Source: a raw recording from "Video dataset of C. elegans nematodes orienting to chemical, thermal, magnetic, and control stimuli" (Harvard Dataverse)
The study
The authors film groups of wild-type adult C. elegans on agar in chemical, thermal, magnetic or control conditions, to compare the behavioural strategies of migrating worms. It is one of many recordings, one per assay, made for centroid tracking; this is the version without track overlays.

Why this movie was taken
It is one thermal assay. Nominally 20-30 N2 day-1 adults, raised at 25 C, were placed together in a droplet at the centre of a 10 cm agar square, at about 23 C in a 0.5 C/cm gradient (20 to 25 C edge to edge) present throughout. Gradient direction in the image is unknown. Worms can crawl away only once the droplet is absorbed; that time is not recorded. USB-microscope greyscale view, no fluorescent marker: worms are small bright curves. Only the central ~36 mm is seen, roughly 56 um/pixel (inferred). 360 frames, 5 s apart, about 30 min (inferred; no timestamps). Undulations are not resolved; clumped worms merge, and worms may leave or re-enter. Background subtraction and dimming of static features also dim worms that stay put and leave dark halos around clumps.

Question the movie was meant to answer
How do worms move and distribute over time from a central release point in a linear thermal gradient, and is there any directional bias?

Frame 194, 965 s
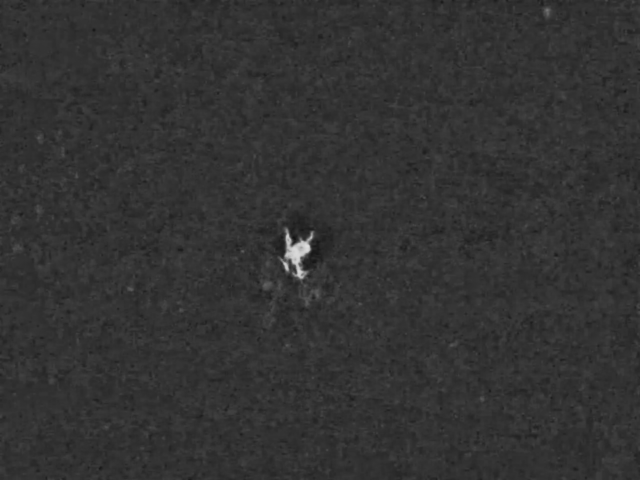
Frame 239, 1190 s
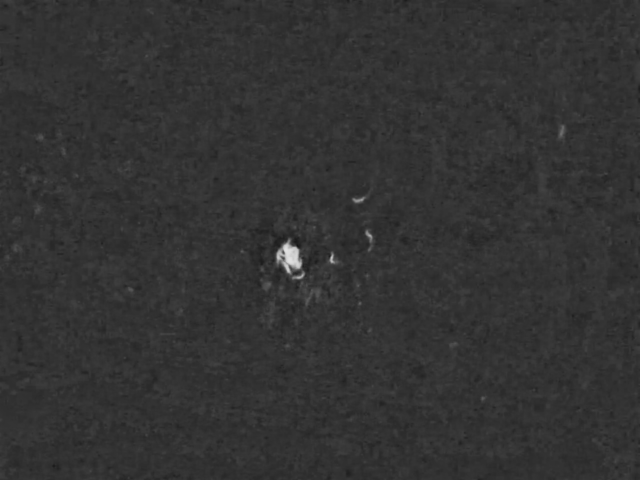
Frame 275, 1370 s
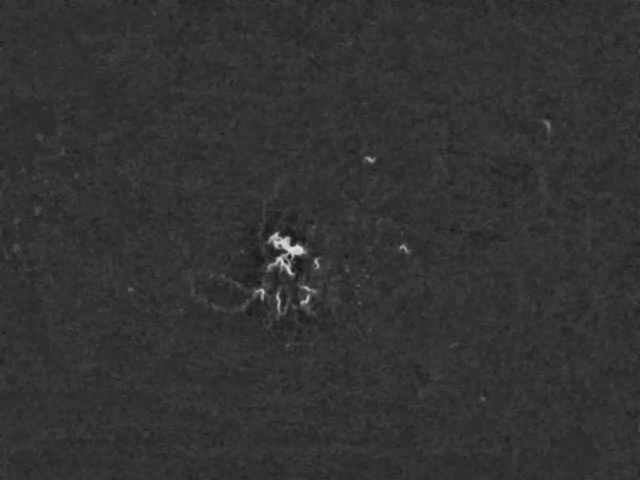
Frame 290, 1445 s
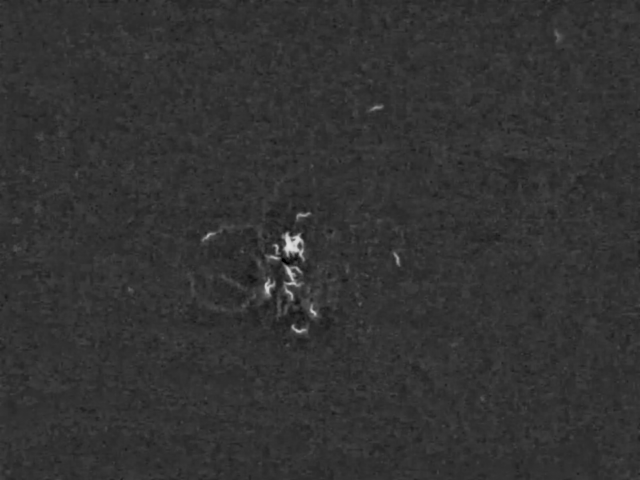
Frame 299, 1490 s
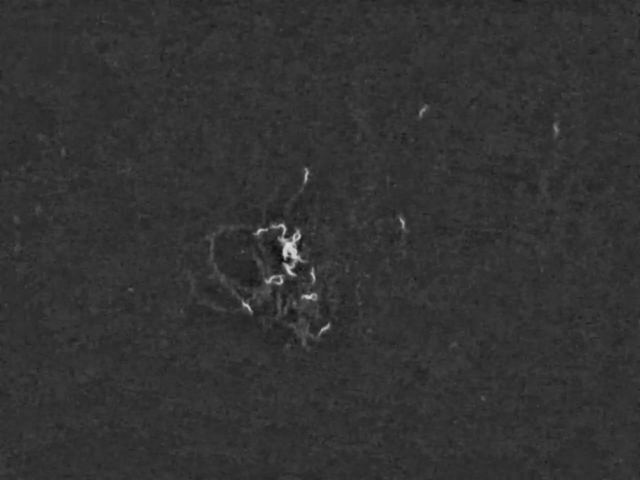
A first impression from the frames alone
The long-range runner patrols a narrow, nearly straight band, as an isotherm-tracking worm might. Seen in the sampled frames: from 965 to 1795 s this worm (assumed to be one animal) shuttles back and forth over roughly 10 mm along the image's vertical axis, but its horizontal position stays within about 3.5-4 mm and shifts only slightly outward late on. The notes call it 'stalled' or moving 'across the outward line' several times without joining these into one pattern. Established knowledge: C. elegans can track isotherms near its cultivation temperature. Inference: if the gradient runs across the band, the worm spanned only about 0.2 C in 14 minutes while covering far more ground along the band. The gradient axis is unknown and this is one worm. An agar ridge, a moisture boundary, a run that happened to be elongated, or loss of excursions past the upper frame edge could give the same shape. The first free worm shows no such band.

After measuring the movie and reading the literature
One worm shuttles along a loose vertical band
One worm far from the release point spent 14 minutes going back and forth mainly along one image direction, but the direction of the temperature gradient was not recorded and the other worms showed no common direction, so this cannot be called following a line of equal temperature.

The test this claim needs, comparing the band with the gradient axis, cannot be run because the gradient direction was not recorded. What follows is about one worm in one movie.

The worm is real and is one animal. It left the clump near frame 152, moved up and right, and was followed to frame 360 without a missing frame. From 965 s it shuttled over 10.8 mm vertically and 5.0 mm horizontally, 14-21 mm from release, drifting slowly outward (scale inferred). No whole excursion was lost above the frame.

Its overall shape, SD ratio 2.2, is what an isotropic wanderer with the same steps and turns gives (p about 0.45). Its headings are less ordinary: long runs cluster on the vertical, and mean square displacement at 80 s is about eightfold larger along it. It is 1 of 33 long tracks in six movies to pass 0.05. But it was chosen by eye, its second half alone is not significant in headings (p=0.175), and over 33 tracks the heading result does not survive correction (inference).

If the bias were set by temperature, companions might share it. With the runner excluded, 23 other track pieces in this movie show no common axis (heading p=0.16, runs p=0.50), in a test able to see a 1.5-fold stretch. Yet most stayed near the clump; only four far pieces exist. The first free worm, in the same region, is mixed: its patch is elongated 82 degrees away and its headings have no axis, but its seven long runs favour the same vertical (p=0.06). That counts for a shared cue, thermal or physical. A few tests on other thermal plates reach nominal significance on other axes (TTX2, TTX12), which many tests could give.

Against precise isotherm following: a 5 mm width would be 0.25 C, and the runner first crossed 15 mm horizontally. With a horizontal gradient it would be 1.3-2.7 C below cultivation temperature (inference); print is divided on whether isotherms are followed there.

A physical cue is possible: three downward excursions stop near old tracks and a faint streak, but the streak runs across the band and may be a processing ghost. Background subtraction could create such streaks, not the moving worm; frame sampling at 5 s hides undulations, not the shuttling.

Controls gave only six comparable tracks, none anisotropic. Nearest opened paper: PMC5662291, population-level spread along isotherms. The preprint could not be read.

Verdict: shuttling seen, narrowness overstated, axial bias in one worm probable, cause untested.

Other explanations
(1) Isotherm tracking, about 20%. FOR: axial bias of headings and width; first worm's few long runs on the same axis; qualitatively like PMC5662291. AGAINST: no shared axis among companions; band 5 mm wide (0.25 C if the gradient is horizontal) whereas isotherm following is called extremely precise; the first worm's patch is elongated about 82 deg away and it travelled outward across the axis; the runner itself first covered 14.9 mm in x. If the gradient is horizontal the band is at about 23.7 or 22.3 C, 1.3-2.7 C below cultivation (inference). PMC1450292 reports no up/down bias below set-point; PMC5951592 does find isothermal migration away from Tc, which weakens this objection.
(2) Physical cue in that region (ridge, moisture edge, old trails), about 20%. FOR: three downward excursions end at y=183-194 near the first worm's tracks and a dark streak; two worms there run on similar axes. AGAINST: the streak runs roughly horizontally, no vertical line in the early median; the streak may be a background-subtraction ghost of later trails.
(3) Image or processing artefact, about 5%: a shared image axis is not seen across six movies (heading axes 56, 111, 26, 93, 89, 25 deg); a small pixel-aspect error is not excluded but would not give an eightfold ratio.
(4) Identity swap or loss above the edge, about 3%: gap-free track.

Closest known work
Nearest: PMC5662291 (opened; Fig. 4 caption read, figure not viewed): worms started at cultivation temperature (15 C) in a linear gradient diffuse more along isotherms than across, with significant cross-isotherm movement, 688 tracks. Same: larger spread along one axis. Differs: known gradient axis, population, start at Tc. It also describes local search in a new environment.
PMC5951592 (passages read): isothermal migration in fed worms in a linear gradient, at Tc and other temperatures; known axis, population model.
PMC1450292 (passages read): isotherms followed near Tc; no up/down bias below.
PMC7322292, PMC7819614 (passages read): treat isothermal tracking as established.
Luo et al. 2006, J Exp Biol: not opened, seen only as a citation.
Left as new: nothing demonstrated; only an unexplained axial bias in one worm.

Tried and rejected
A 16 px follower lost the runner and locked on the clump; discarded for a 27 px gate. SD ratio as evidence of a band: same as null. My first companion test (85 runs, 27 tracks) could have included fragments of the runner; rerun with it excluded. My first statement that the first worm had no axis was too strong: its headings have none, its 7 long runs do, p=0.06. Population axis in other movies: TTX12 p=0.025 for runs in a check, 0.079 for runs and 0.047 for headings in a check (axis 77-93 deg); TTX2 distant worms, runs p=0.009 on 8 deg (18 runs, 4 tracks). With 24 such tests in a check these are not convincing, but they go against 'no shared axis on any thermal plate'; the gradient axis is unknown there too. CTRL10 windows with huge anisotropy are a slowly displaced object, not shuttling. Streak as cause: not separable from processing ghosts. Diacetyl movies not opened (limit of 5).

